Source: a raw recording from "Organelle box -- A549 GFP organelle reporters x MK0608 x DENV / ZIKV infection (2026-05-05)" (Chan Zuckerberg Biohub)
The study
Live A549 human lung adenocarcinoma cells carry one GFP organelle marker and one mCherry virus reporter per well. Wells combine MK-0608, an inhibitor of viral genome replication, or its solvent DMSO with no infection or with dengue or Zika virus.

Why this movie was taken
It is one of 15 fields of well E4 (Zika virus, DMSO), part of a systematic set; nobody chose it for what it shows. Uninfected wells with DMSO (E2) or 30 µM MK-0608 (E3) are the comparisons with this marker. Top left: GFP-SEC61B, endoplasmic reticulum, maximum projection that may not span the whole cell depth. Top right: label-free phase, one plane. Bottom left: mCherry pAL17, a ZIKV translocation sensor; from general knowledge, not the record, such sensors are anchored in the endoplasmic reticulum and enter the nucleus once the viral protease cuts them. Bottom right: merge, GFP green, mCherry magenta. Four frames at 0, 6, 12 and 18 h after the first; filming began a few hours after virus was added, exact delay and dose not given. 0.353 µm per pixel; gamma 0.7, fixed contrast, bright parts may saturate; no correction for bleaching, drift or focus. Cells can move, divide or detach unseen between frames.

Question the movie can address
Do the distribution of the ER marker, the location of the sensor and the look of the cells change over 18 h in the Zika-infected well, and if so, when and in which cells?

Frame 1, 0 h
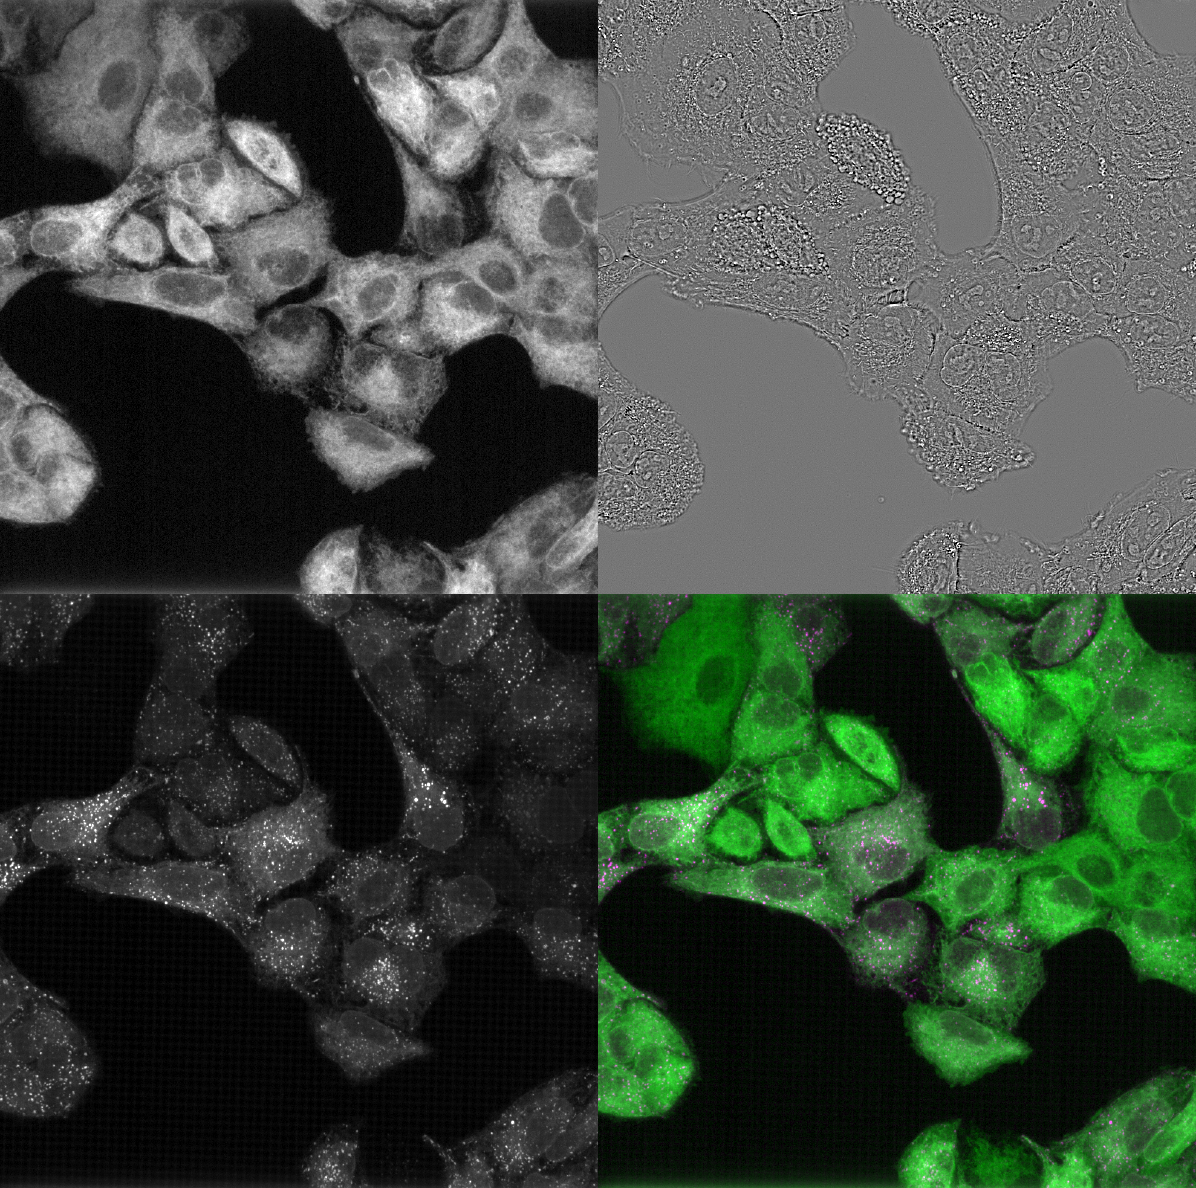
These A549 cells form epithelial islands with free edges. SEC61B, part of the translocon through which new proteins enter the ER, marks a membrane network continuous with the nuclear envelope. Zika, like other flaviviruses, makes its polyprotein at this membrane and is known to remodel it into replication compartments. The viral NS2B-NS3 protease cuts the polyprotein and should also free the ER-anchored sensor to enter nuclei, so the movie can ask whether sensor relocation and ER rearrangement occur in the same cells, and in which order.

For now the ER looks largely ordinary: it spreads through the cytoplasm, rims darker nuclei and thins to a lacy network at some cell margins. A few cells concentrate it beside the nucleus, which cell thickness alone could explain. The sensor varies between cells and is mostly faint, with bright puncta that are probably mCherry collected in lysosomes or endosomes. Some nuclei carry a weak diffuse signal, but none clearly outshines its cytoplasm, so protease activity is not evident. That does not exclude early infection.

Most cells are spread and attached. Compact cells in two places are packed with refractile granules, perhaps stressed or vesicle-rich; with infection so recent, the virus need not be the cause.

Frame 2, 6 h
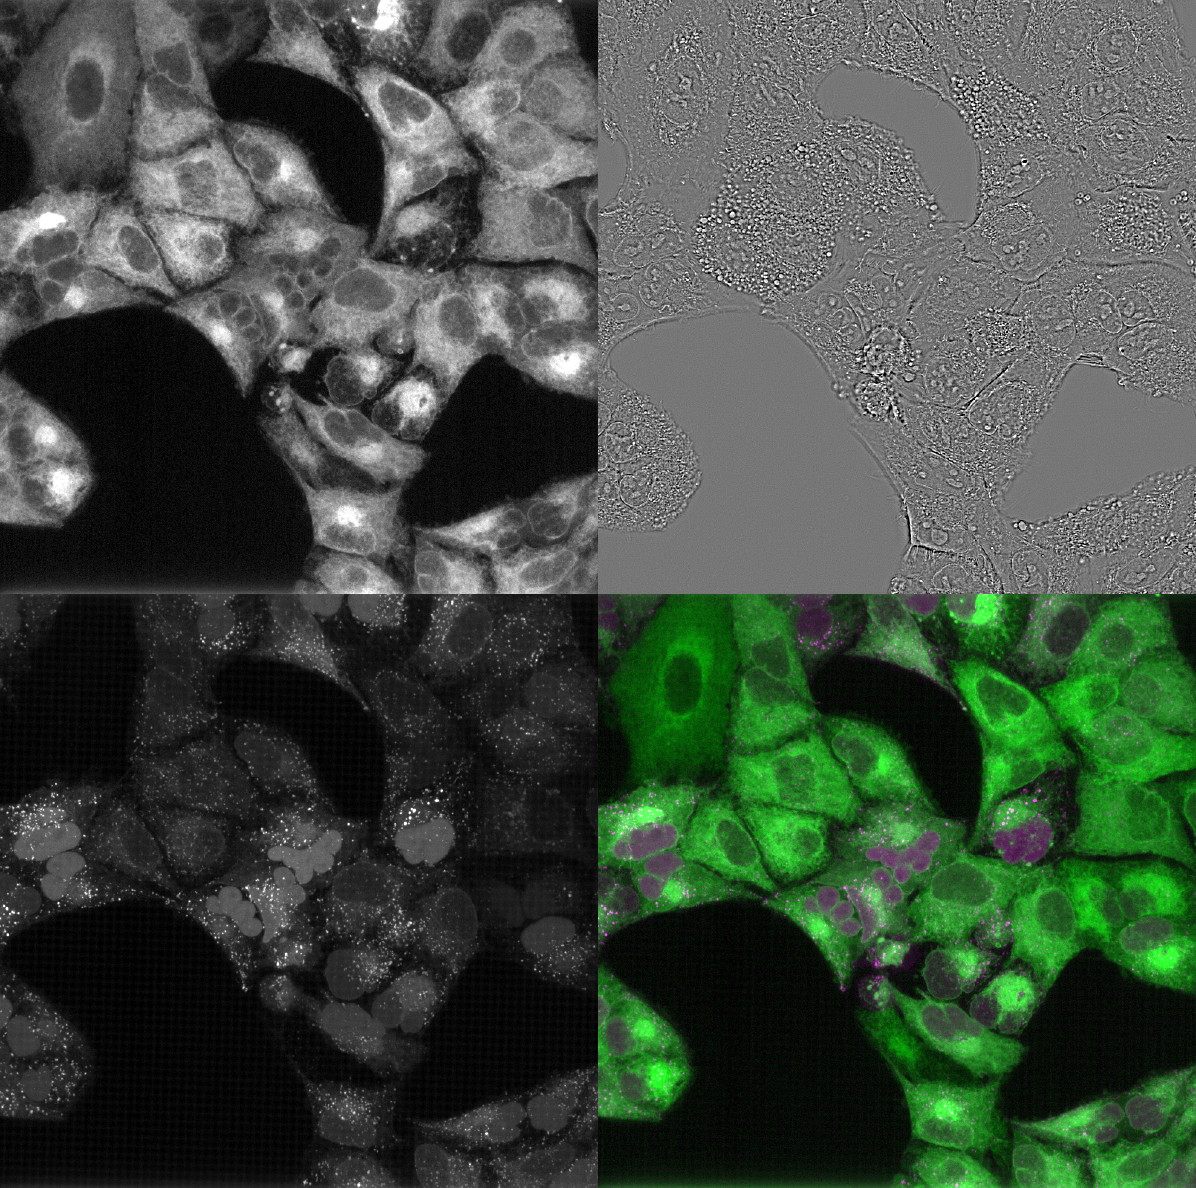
Viral protease is now probably active in many cells: the sensor fills their nuclei evenly and outshines the surrounding cytoplasm, as expected if NS2B-NS3 has cut it from the ER. In many of the same cells SEC61B has gathered into a dense mass beside the nucleus, often against an indented side and in one central cell as a ring around a dark core. Zika is known to collect ER into such perinuclear replication compartments (PMC10754076), sometimes as a ring around the microtubule-organizing centre (PMC8699624). Neighbours with dim nuclei mostly keep an even ER, so infection looks patchy, although cells with almost no sensor, such as the large spread one, cannot be judged by their nuclei.

Both changes arose within one interval, so in most cells their order is unresolved. One cell at the upper gap has an ER patch while its nucleus only equals its cytoplasm in sensor.

Some cells hold clusters of rounded, ER-rimmed compartments. The sensor fills them, so they are probably nuclear lobes or micronuclei. Lobed nuclei also occur in uninfected wells, so lobing alone does not report infection.

Small, rounded, blebbed bodies in the central group suggest that some cells are dying. The granule-packed cells have spread; most show dim nuclei and even ER, but the one at the gap now carries the ER patch, so granules neither mark nor exclude infection.

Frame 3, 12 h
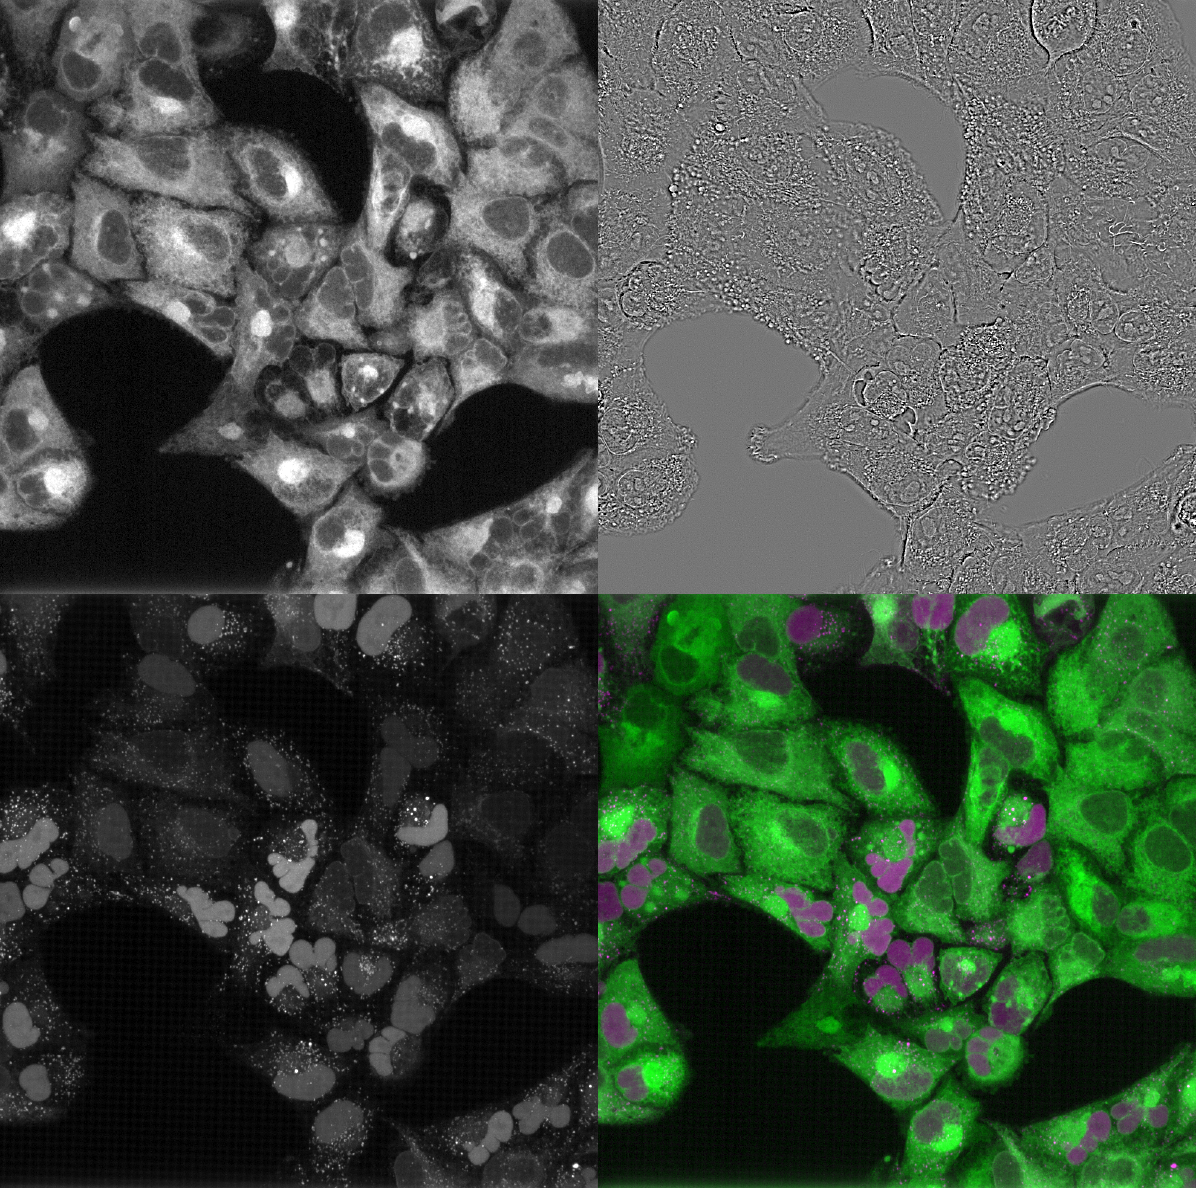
Viral protease activity has probably risen and spread: nuclei already bright at 6 h carry roughly 1.6 times more sensor, and more nuclei now stand out from their cytoplasm, the brightest several-fold. Diffuse sensor and puncta in the cytoplasm fade meanwhile, as expected if the ER-anchored pool is being cut, although less new sensor could contribute. Many of these cells also pack SEC61B into a compact mass, with the nucleus bent or lobed around it, consistent with replication membranes pressing on the nucleus, although ER crowding alone could do this. A few hold several smaller SEC61B globules as well, perhaps separate ER clusters.

Two cells bordering the upper gap hint at order, as does a third to its left. All have dense ER masses beside the nucleus, yet their nuclear sensor is only weak to moderate, so ER gathering can be conspicuous before the sensor is strong. Low sensor expression could also explain this. Lobed nuclei with little sensor show that lobing is not specific to protease activity.

Two sensor-poor cells with uneven ER occupy the place of the large spread cell, perhaps its daughters. Cell shape is starting to change: a rounded cell with condensed ER stands out at the upper edge of the field, and clear pockets border a few strongly positive cells. Other cells keep even ER and dim nuclei, and most remain attached, so widespread death has not followed.

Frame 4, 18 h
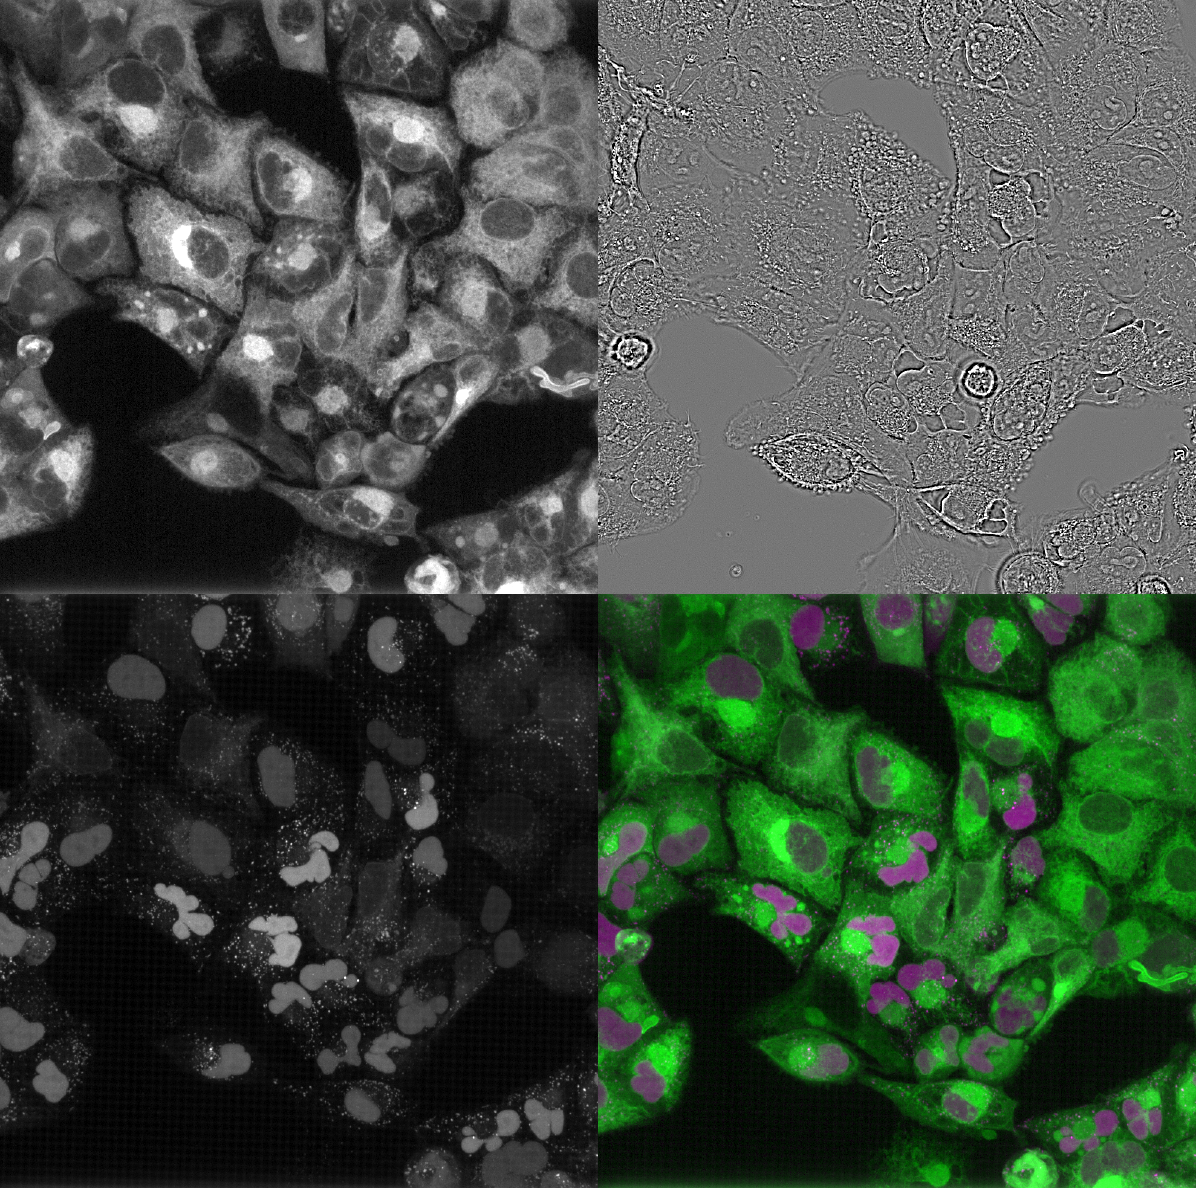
Zika's protease probably keeps engaging new cells, while most strongly positive lobed nuclei gain sensor more slowly, by about 5 to 30% since 12 h. Of the two cells at the upper gap with early ER masses, one now has slightly brighter nuclear sensor and the other stays weak. Left of that gap, the cell that already had a dense ER mass at 12 h has raised its nuclear sensor about 1.5-fold, so here a conspicuous mass came before the stronger nuclear signal.

Near the centre, a cell has condensed its diffuse perinuclear SEC61B into an intense crescent against the nucleus. Its nuclear sensor has risen too but is still under a third of that in the brightest lobed nuclei. This fits the same order, although low sensor expression remains possible. Some sensor-positive cells leave only sparse ER around their central mass, suggesting redistribution. In a cell at the right-hand gap, folded SEC61B globules have given way to a bright ribbon in the same place, probably reshaped ER.

More rounded, refractile cells have appeared, two with condensed SEC61B signal. They may be dying or, less likely, dividing. Several sensor-positive cells have drawn into compact bodies bordered by clear pockets, probably retraction or swelling. Most cells stay attached, and several on the right keep even ER and dim nuclei. Sampled uninfected fields with this marker show neither strong nuclear sensor nor comparable growth of dense ER at this time, which supports attributing these changes to Zika.

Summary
Zika makes its polyprotein at the ER and is known to gather that membrane into perinuclear replication compartments (PMC10754076). Its NS2B-NS3 protease should also free the ER-anchored sensor to enter nuclei. At 0 h, A549 cells had a largely even SEC61B network and mostly faint, punctate sensor, with no nucleus clearly outshining its cytoplasm. By 6 h, many nuclei had filled with sensor, and many of the same cells had gathered SEC61B into a dense mass beside an indented or lobed nucleus. By 12 h, sensor-positive nuclei were brighter and more numerous while cytoplasmic sensor faded. By 18 h, most strongly positive nuclei gained sensor more slowly and a few other cells gained it; one cell condensed its ER into a crescent beside a nucleus with only modest sensor. Neighbours with even ER and dim nuclei persisted, so the response was patchy. Rounded, possibly dying cells appeared from 12 h, but most cells stayed attached.

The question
The movie answers largely yes. Neither ER gathering nor nuclear sensor is evident beyond baseline at 0 h; both are present in many cells at 6 h, and more cells show them at 12 and 18 h. The share of cell area with dense ER about doubled over 18 h, whereas it stayed low or fell in three sampled uninfected fields (two with DMSO, one with MK-0608). Those fields developed no strong nuclear sensor, while a second field of the Zika well showed both changes, so infection is the likely cause. One well per condition was compared, without infection staining. The match between the changes is imperfect, and uneven sensor expression blurs it. Cell appearance changes less consistently: blebbed bodies at 6 h, rounding and clear pockets from 12 h, without widespread detachment. Six-hour gaps hide exact onset, divisions and many cell identities.

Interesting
1. ER may gather before strong sensor entry. One cell at the upper gap had an ER patch at 6 h with no nuclear excess of sensor, which followed by 12 h; a cell left of the gap had its mass at 12 h and brightened later. Confidence is moderate at best, because the sensor may simply take longer to accumulate. Filming every 15–30 minutes, normalising to each cell's total sensor and staining for NS3 and double-stranded RNA would test it.

2. Many sensor-positive nuclei are lobed or split into rounded compartments from 6 h. ER masses may deform them, or division may have failed. A few cells had such nuclei at 0 h, some lobed nuclei lack sensor, and uninfected wells contain lobed, even flower-shaped nuclei, so lobing is not specific to infection. Counts across wells, plus DNA and lamin imaging through mitosis, would show whether Zika makes it more frequent.

3. Some cells hold bright, round SEC61B globules at 12 and 18 h, and two intense ribbon-like structures appear at 18 h. The larger ribbon lies in a cell margin that held folded globules at 12 h, so it is probably reshaped ER rather than debris. Globules may be separate ER clusters, which in other live imaging of Zika infection move inward and merge (PMC10754076), or overexpression aggregates. Confidence is low. Electron microscopy of the same cells and endogenous ER markers would help.

